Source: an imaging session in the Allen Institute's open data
# Two motor cortex neurons that paid best together, but seldom overlapped

In this session a mouse could pull a water spout towards itself with the activity of two neurons in its motor cortex. Either neuron moved the spout slowly, and both together moved it three times as fast. Yet over 38 minutes the two cells were active together only half as often as chance would give, and the mouse won just 34 of 196 trials.

The two cells had different habits. One, here called neuron A, became active after a trial began and shut off when the mouse licked. The other, neuron B, fired in brief bursts, often with licking and other movements. Licking could therefore stall the spout just short of the goal, although most failures never got that far. Meanwhile other cells switched on and off for a minute or two at a time, largely regardless of the trials.

These are observations on 13 hand-picked cells in one mouse on one day. The mechanisms offered for them are interpretations, since nothing was stimulated or silenced.

## The circuit and the task

The cells lay 125 micrometres deep in primary motor cortex, in the upper part of layer 2/3. Excitatory neurons in this layer combine input from sensory cortex, thalamus and each other, and they feed the deeper neurons that send commands out of the cortex. In this six-month-old female they made the calcium indicator jGCaMP8s, which brightens when a cell fires, and were imaged 30 times a second. Activity is given below as percent brightness above each cell's own quiet baseline, and includes some background light.

The head-fixed mouse first sat for five minutes with no task. Then each trial began with the spout withdrawing and a tone, and the two neurons had ten seconds to bring the spout 6 mm closer, in 11 steps. If it arrived, a lick released water. The rig registered the neurons' activity within about a tenth of a second throughout the session. The mouse's earlier training is not documented.

The usual version of this task uses one neuron. Mice typically raise that cell's activity and improve within tens of trials, while most surrounding cells change little (Daie and colleagues, 2026, bioRxiv preprint). The present session asked for something more: a particular relationship between two cells.

## Joint activity paid, but did not grow

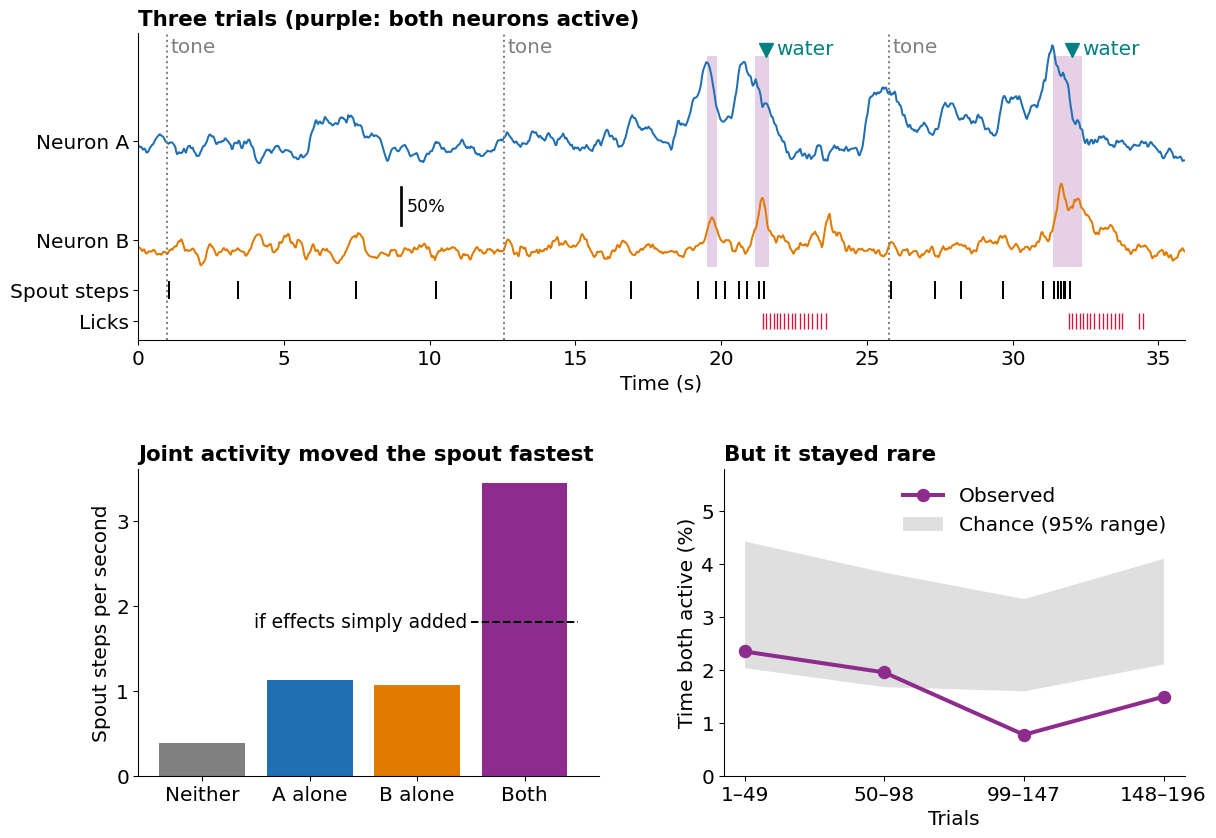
*Top: one failed and two rewarded trials. Bottom: spout speed in each state of the pair, and how often both cells were active compared with pairing them from different trials.*

The rule linking the cells to the spout has to be inferred from how the spout moved. Counting a cell as active when it exceeded the threshold set on the rig, the spout made 1.1 steps per second with A alone, 1.1 with B alone and 3.4 with both. With neither it crept at 0.4, probably on brief flickers of noise. Simple addition would have given 1.8 for the pair. Allowing for a joint bonus raised the share of spout speed predicted in held-out trials from 41% to 67%.

Because a win needed about one step per second for the whole trial, either cell alone was barely enough. At least a fifth of a second of joint activity occurred in 68% of rewarded trials and in 12% of failures.

The pair seldom collected this bonus. Neuron A was active for 38% of trial time and B for 9%, but both were active for only 1.6%. Pairing A from one trial with B from another gave 3.4% (p < 0.001). Across the four quarters of the session, joint activity took up 2.3%, 1.9%, 0.8% and 1.5% of the time, and rewards numbered 11, 9, 7 and 7. There was one better stretch, with 16 wins between trials 35 and 82, but 24 straight failures followed it.

One change did look like learning. Neuron A's active time rose from 22% in the first quarter to 48% in the last, while B's fell from 16% to 7%. Perhaps the circuit came to lean on the cell that was easier to drive. However, the thresholds were adjusted along the way and B's baseline faded by about a tenth. Against a fixed level, A rose from 25% to 41%, but it had spent 56% of the rest period above that same level, or 39% after discounting its brighter resting baseline. Its rise could simply be a return towards its resting habits.

## The opposition seems to predate the task

During the task A and B had a correlation of −0.13. That is small, but it made them one of the five most opposed of the 78 pairs. Most pairs were slightly positively correlated, as expected when cells share input and background light. At rest the value was similar, −0.11, though borderline in so short a recording (p about 0.06). It came from just eight large bursts in B, during which A averaged 13% against 34% at other times.

The wider pattern carried over more clearly. Pairs whose second-to-second activity went together at rest tended to go together in the task, with a correlation of 0.56 across pairs (p < 0.001). For comparison, the two halves of the task agreed at 0.78. The task therefore worked largely with relationships that already existed.

This fits other work showing that correlations in motor cortex are mostly preserved during learning that lasts less than an hour (Sadtler and colleagues, 2014, as summarised by Daie and colleagues, who nonetheless found that local connectivity changes). A plausible account is that the mouse can readily turn existing patterns up or down, and that none of those patterns held both A and B for long. One session cannot show that the pairing was unlearnable. Thirty-four rewards may have been too few to teach it.

## Licking switches A off and B on

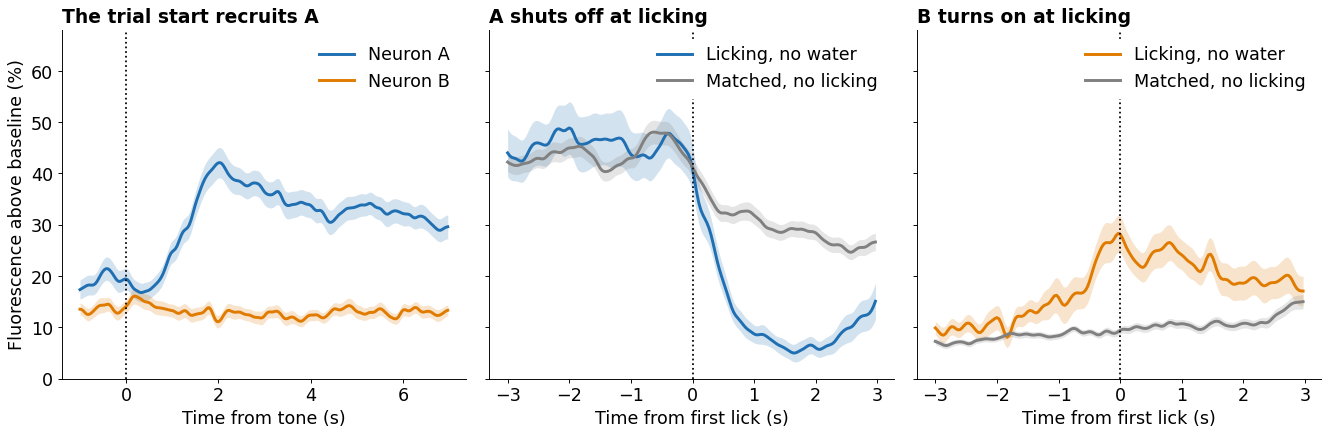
*Left: the two controlling neurons at the start of trials that followed a failure. Middle and right: the same cells at the first lick of 44 unrewarded trials. Grey shows lick-free moments with similar preceding activity in A. Bands are standard errors.*

Neuron A was the one cell strongly recruited by the start of a trial. After failures it climbed from 19% to 42% above baseline, reaching halfway at 1.4 seconds and peaking at 2 seconds. That is far too slow for a direct response to sound, and it suggests that A took part in something the mouse did after the tone. The rise was about the same in the first and last quarters (19 and 22 percentage points), so it was probably not acquired here. Neuron B showed no comparable rise.

Licking reversed their roles. Licks registered only once the spout was within reach, at about eight steps, and the mouse licked in 40 of the 44 failed trials that reached nine or more. These dry licks separate the act of licking from the receipt of water. In the 44 failed trials with licking after the tone, A fell from 45% to 10% about a second after the first contact, losing half its signal within 0.4 seconds. At matched moments without licking it fell only to 31%, and the licking value was the lower one in 42 of the 44 cases.

Neuron B rose about half a second before the tongue touched the spout. A second after contact it stood at 24%, against 10% at the matched moments. Three other cells also roughly doubled their signal or more during dry licking.

The switch probably reflects movement more broadly. On 87 occasions the brain shifted slightly with no recorded lick, a sign that the animal had moved. B then rose from 9% to 21%, and A fell from 26% to 19%. Some of these events may have been licks that missed the spout.

Movement can also fake such changes by sliding a cell out of its measured outline. The image shifted about 3 micrometres during licking. But movements did not dim A when it was already silent, and even the largest shifts lowered its floor by only about five points. The opposition between the cells weakened but survived, at −0.08, after allowing for measured motion.

A plausible mechanism is that input accompanying mouth or body movement excites B and suppresses A, either through local inhibitory cells or by withdrawing A's drive. The dip in A was deepest about 0.6 seconds after B's activity. This does not show that B inhibits A, since both could follow a common command.

The switch may have worked both for and against the mouse. As B came on and A had yet to fade, the two briefly overlapped, and joint activity filled 27% of the last second before rewards. Of the trials in which licking began with at least 1.5 seconds left, 27 were won and 17 lost. In the losses the spout stalled, slowing from 1.5 to 0.5 steps per second.

Licking at the spout does not explain most failures, however. In 118 of the 162, the spout averaged only 6.5 steps and was never licked. Nor does it explain why the cells so seldom overlapped. In the first five seconds of trials, almost always before any contact, joint activity was already only 1.4% against 3.4% by chance.

## Most cells fall quiet after water, and one comes on late

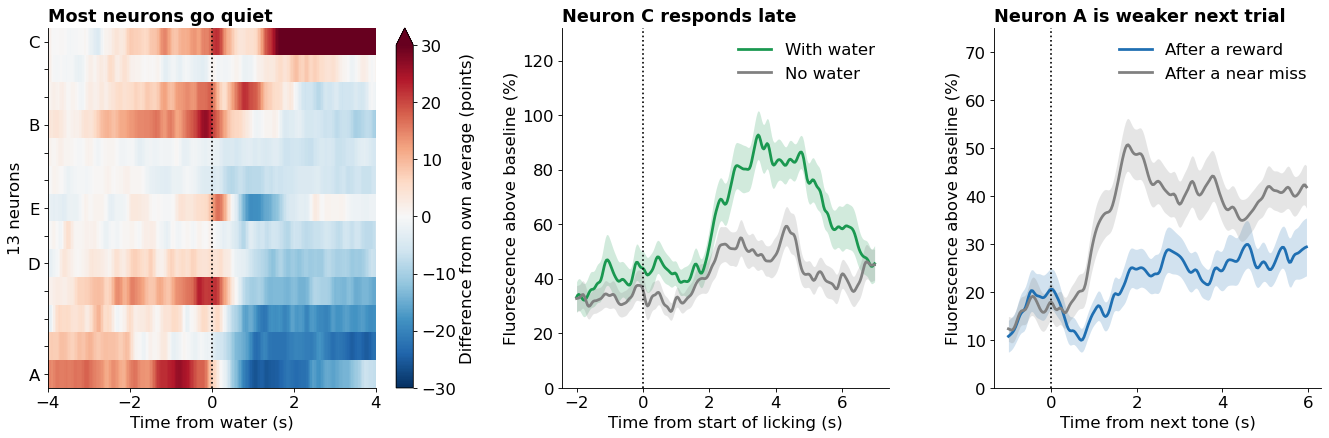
*Left: all 13 neurons around 34 rewards, with blue below and red above each cell's session average. Middle: neuron C after licking with and without water. Right: neuron A on the following trial.*

From one to three seconds after water, 8 of the 13 cells fell below their session averages (each p < 0.001). Five fell by 10 to 21 points, ending close to baseline. The other three fell by only 5 or 6 points, which could reflect dimming of the surrounding mesh of axons and dendrites.

For neuron A, licking was explanation enough: it was equally low after wet and dry bouts. The other four strongly suppressed cells were quieter after water, although two also dipped after dry licking. Another of the four, neuron D, doubled its signal during dry licking, from 21% to 41%, yet sank to 8% after a reward. These cells may distinguish reaching for water from drinking it.

Neuron C, which had no control over the spout, did the opposite. It stayed near its prior level for the first second of drinking and then climbed to about 100% above baseline, peaking 2.5 seconds after the water. It rose on 31 of 34 rewards. Its rise reached halfway at a median of 2.0 seconds, close to when licking usually ended. Even so, its timing did not follow the last lick from one trial to the next (rank correlation −0.07), so it is not simply a signal that licking has stopped.

In the two seconds after a bout, C averaged 89% with water and 45% without, up from 38% and 28% beforehand. Failures with no licking left it unchanged. Its response did not grow when the water valve was later held open about 40% longer. Dry bouts were shorter than wet ones, 6 licks against 17, which is a competing explanation. The difference kept its size among the few bouts of similar length but was no longer statistically secure (p = 0.10).

Motor cortex in rats is known to contain neurons that distinguish successful from failed grasps (a 2025 study in Cerebral Cortex), and C could be such an outcome cell. Its long delay and its smaller rise after dry licking make a plainer guess at least as attractive. It may follow swallowing or some other movement that comes after drinking.

## Success weakens the next attempt

If reward immediately strengthened whatever had produced it, neuron A should have been stronger on the next trial. It was weaker. From one to four seconds after the next tone, A averaged 23% following a reward and 42% following a near miss of nine or more steps (p = 0.002), or 36% following failures of any kind. Neuron B did not differ.

The spout accordingly made 7.0 steps after a reward and 8.6 after a near miss (33 and 44 trials, p < 0.001), or 8.1 after any failure. By the second trial after a reward it was back to 8.4, so the effect lasted about one trial and was not satiety. Most near misses included licking too, but in shorter bouts, so either the water or the longer licking could be responsible.

The next tone typically came only 4.2 seconds after the water, while neuron C was still strongly active. Probably the circuit, or the animal, had not yet left its drinking state when it was asked to start again. This brief carry-over says little about slower reinforcement.

## Many cells run in episodes lasting a minute or more

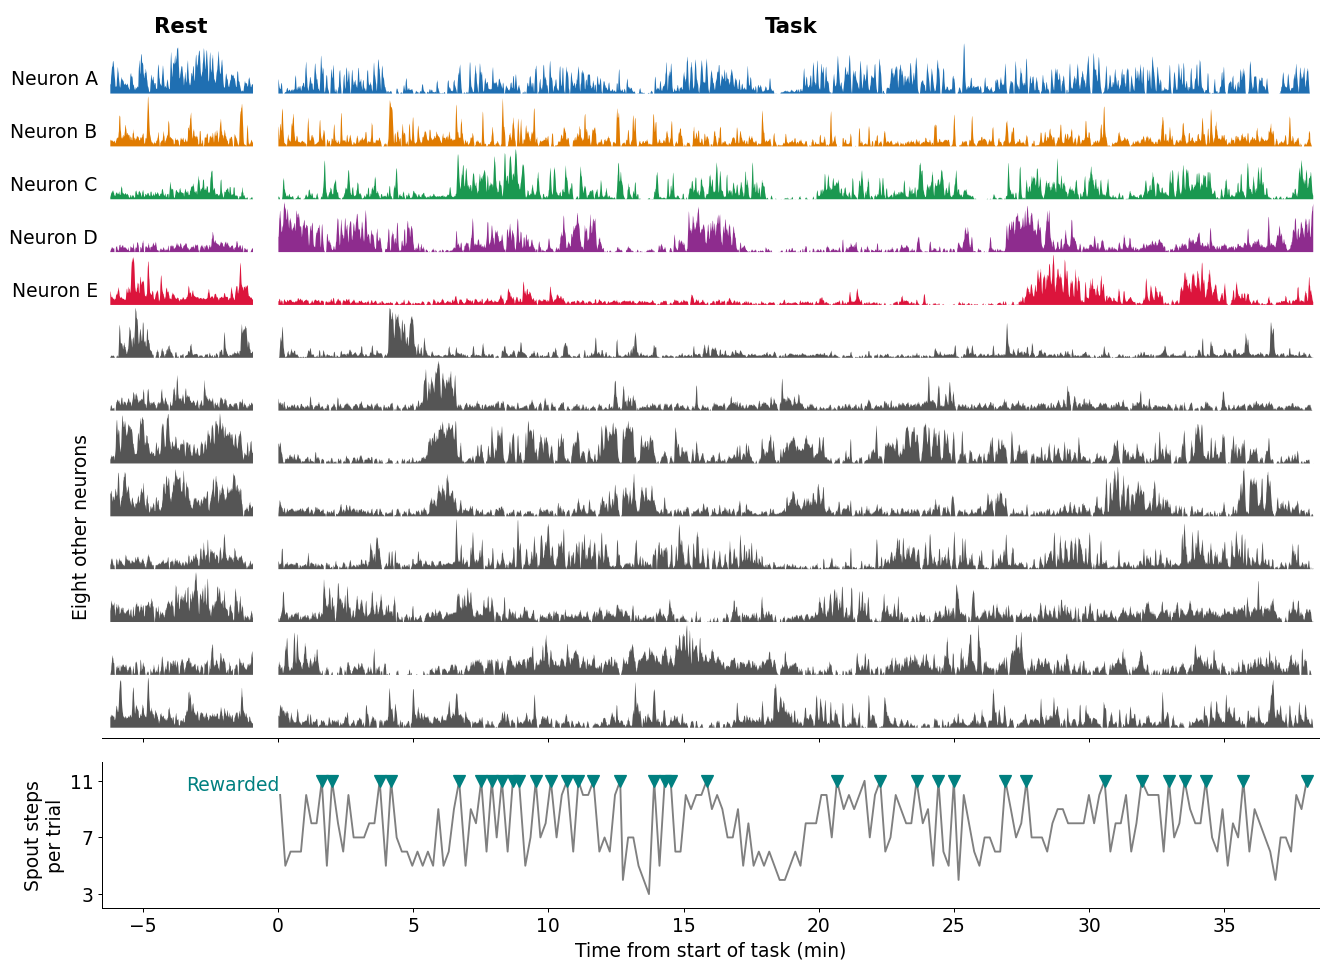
*All 13 neurons through rest and task, smoothed over three seconds and each scaled to its own maximum. The bottom trace shows the spout's progress on each trial.*

Much of the activity in these cells had little to do with the trial clock. Time since the tone explained at most 6% of any neuron's variance. Instead, 12 of the 13 cells carried their average activity from one trial into the next, with correlations of 0.38 to 0.86 between trials about 12 seconds apart. This persistence faded over 13 to 62 seconds, depending on the cell.

Some episodes were close to all or none. Neuron D was almost silent at rest and became active as the task began. At minute 15 it switched on for about 105 seconds, then stayed nearly silent for eight minutes. Neuron E was active at rest but exceeded 50% above baseline for only 1% of the first 27 minutes of the task. Soon afterwards it did so for 69% of a two-minute spell. A short recording would have classed either cell as silent or as highly active, depending on when it was made.

Neuron B was the sole exception, with a trial-to-trial correlation of 0.01. It fired in brief, isolated bursts. The two controlling cells thus differed in timescale as well as in their relation to movement. When A went through a quiet spell, as around minutes 5 and 18, B did not make up the loss and the spout managed only five or six steps a trial.

Drifting focus is an unlikely cause. Measured brain position, including depth, predicted at most about a tenth of any cell's slow variation in held-out stretches, and the bright periods were full of fast calcium transients. A single arousal level is also insufficient. The strongest shared pattern held only 20% of the slow variance, against 14% for unrelated cells, although three cells did switch on together near minute 6. Rewards appeared to launch a few striking episodes, but this did not hold overall: 16% of 63 episode onsets fell within six seconds of a reward, against 18% by chance. Persistence was also present at rest, with a median correlation of 0.42 compared with 0.59 in the task.

Slow fluctuations in single neurons are known from mouse prefrontal cortex, where they are partly tied to arousal and are organised differently from fast activity (Okun and colleagues, 2019, Cerebral Cortex). In motor cortex, one guess is that each episode marks a held posture or a repeated small movement. Several cells, including D, did loosely follow slow sideways shifts of the brain (correlations up to 0.4), as changes of posture might produce. Slow changes in the excitability of individual cells could also make episodes. Without measurements of the limbs, face and pupil, these possibilities remain open.

## What the session suggests

The interface treated A and B as two controls that could be pressed together. In this mouse, rewarded trials instead ran through successive phases: A while the spout approached, B as the animal moved to meet it, and then C once it had drunk. The weak opposition between A and B extended beyond licking, probably predated the task and outlasted 34 rewards. If this holds more widely, how hard a brain-computer interface is to learn may depend on whether the chosen neurons already share a behavioural state, and on whether the act of collecting the reward turns them off.

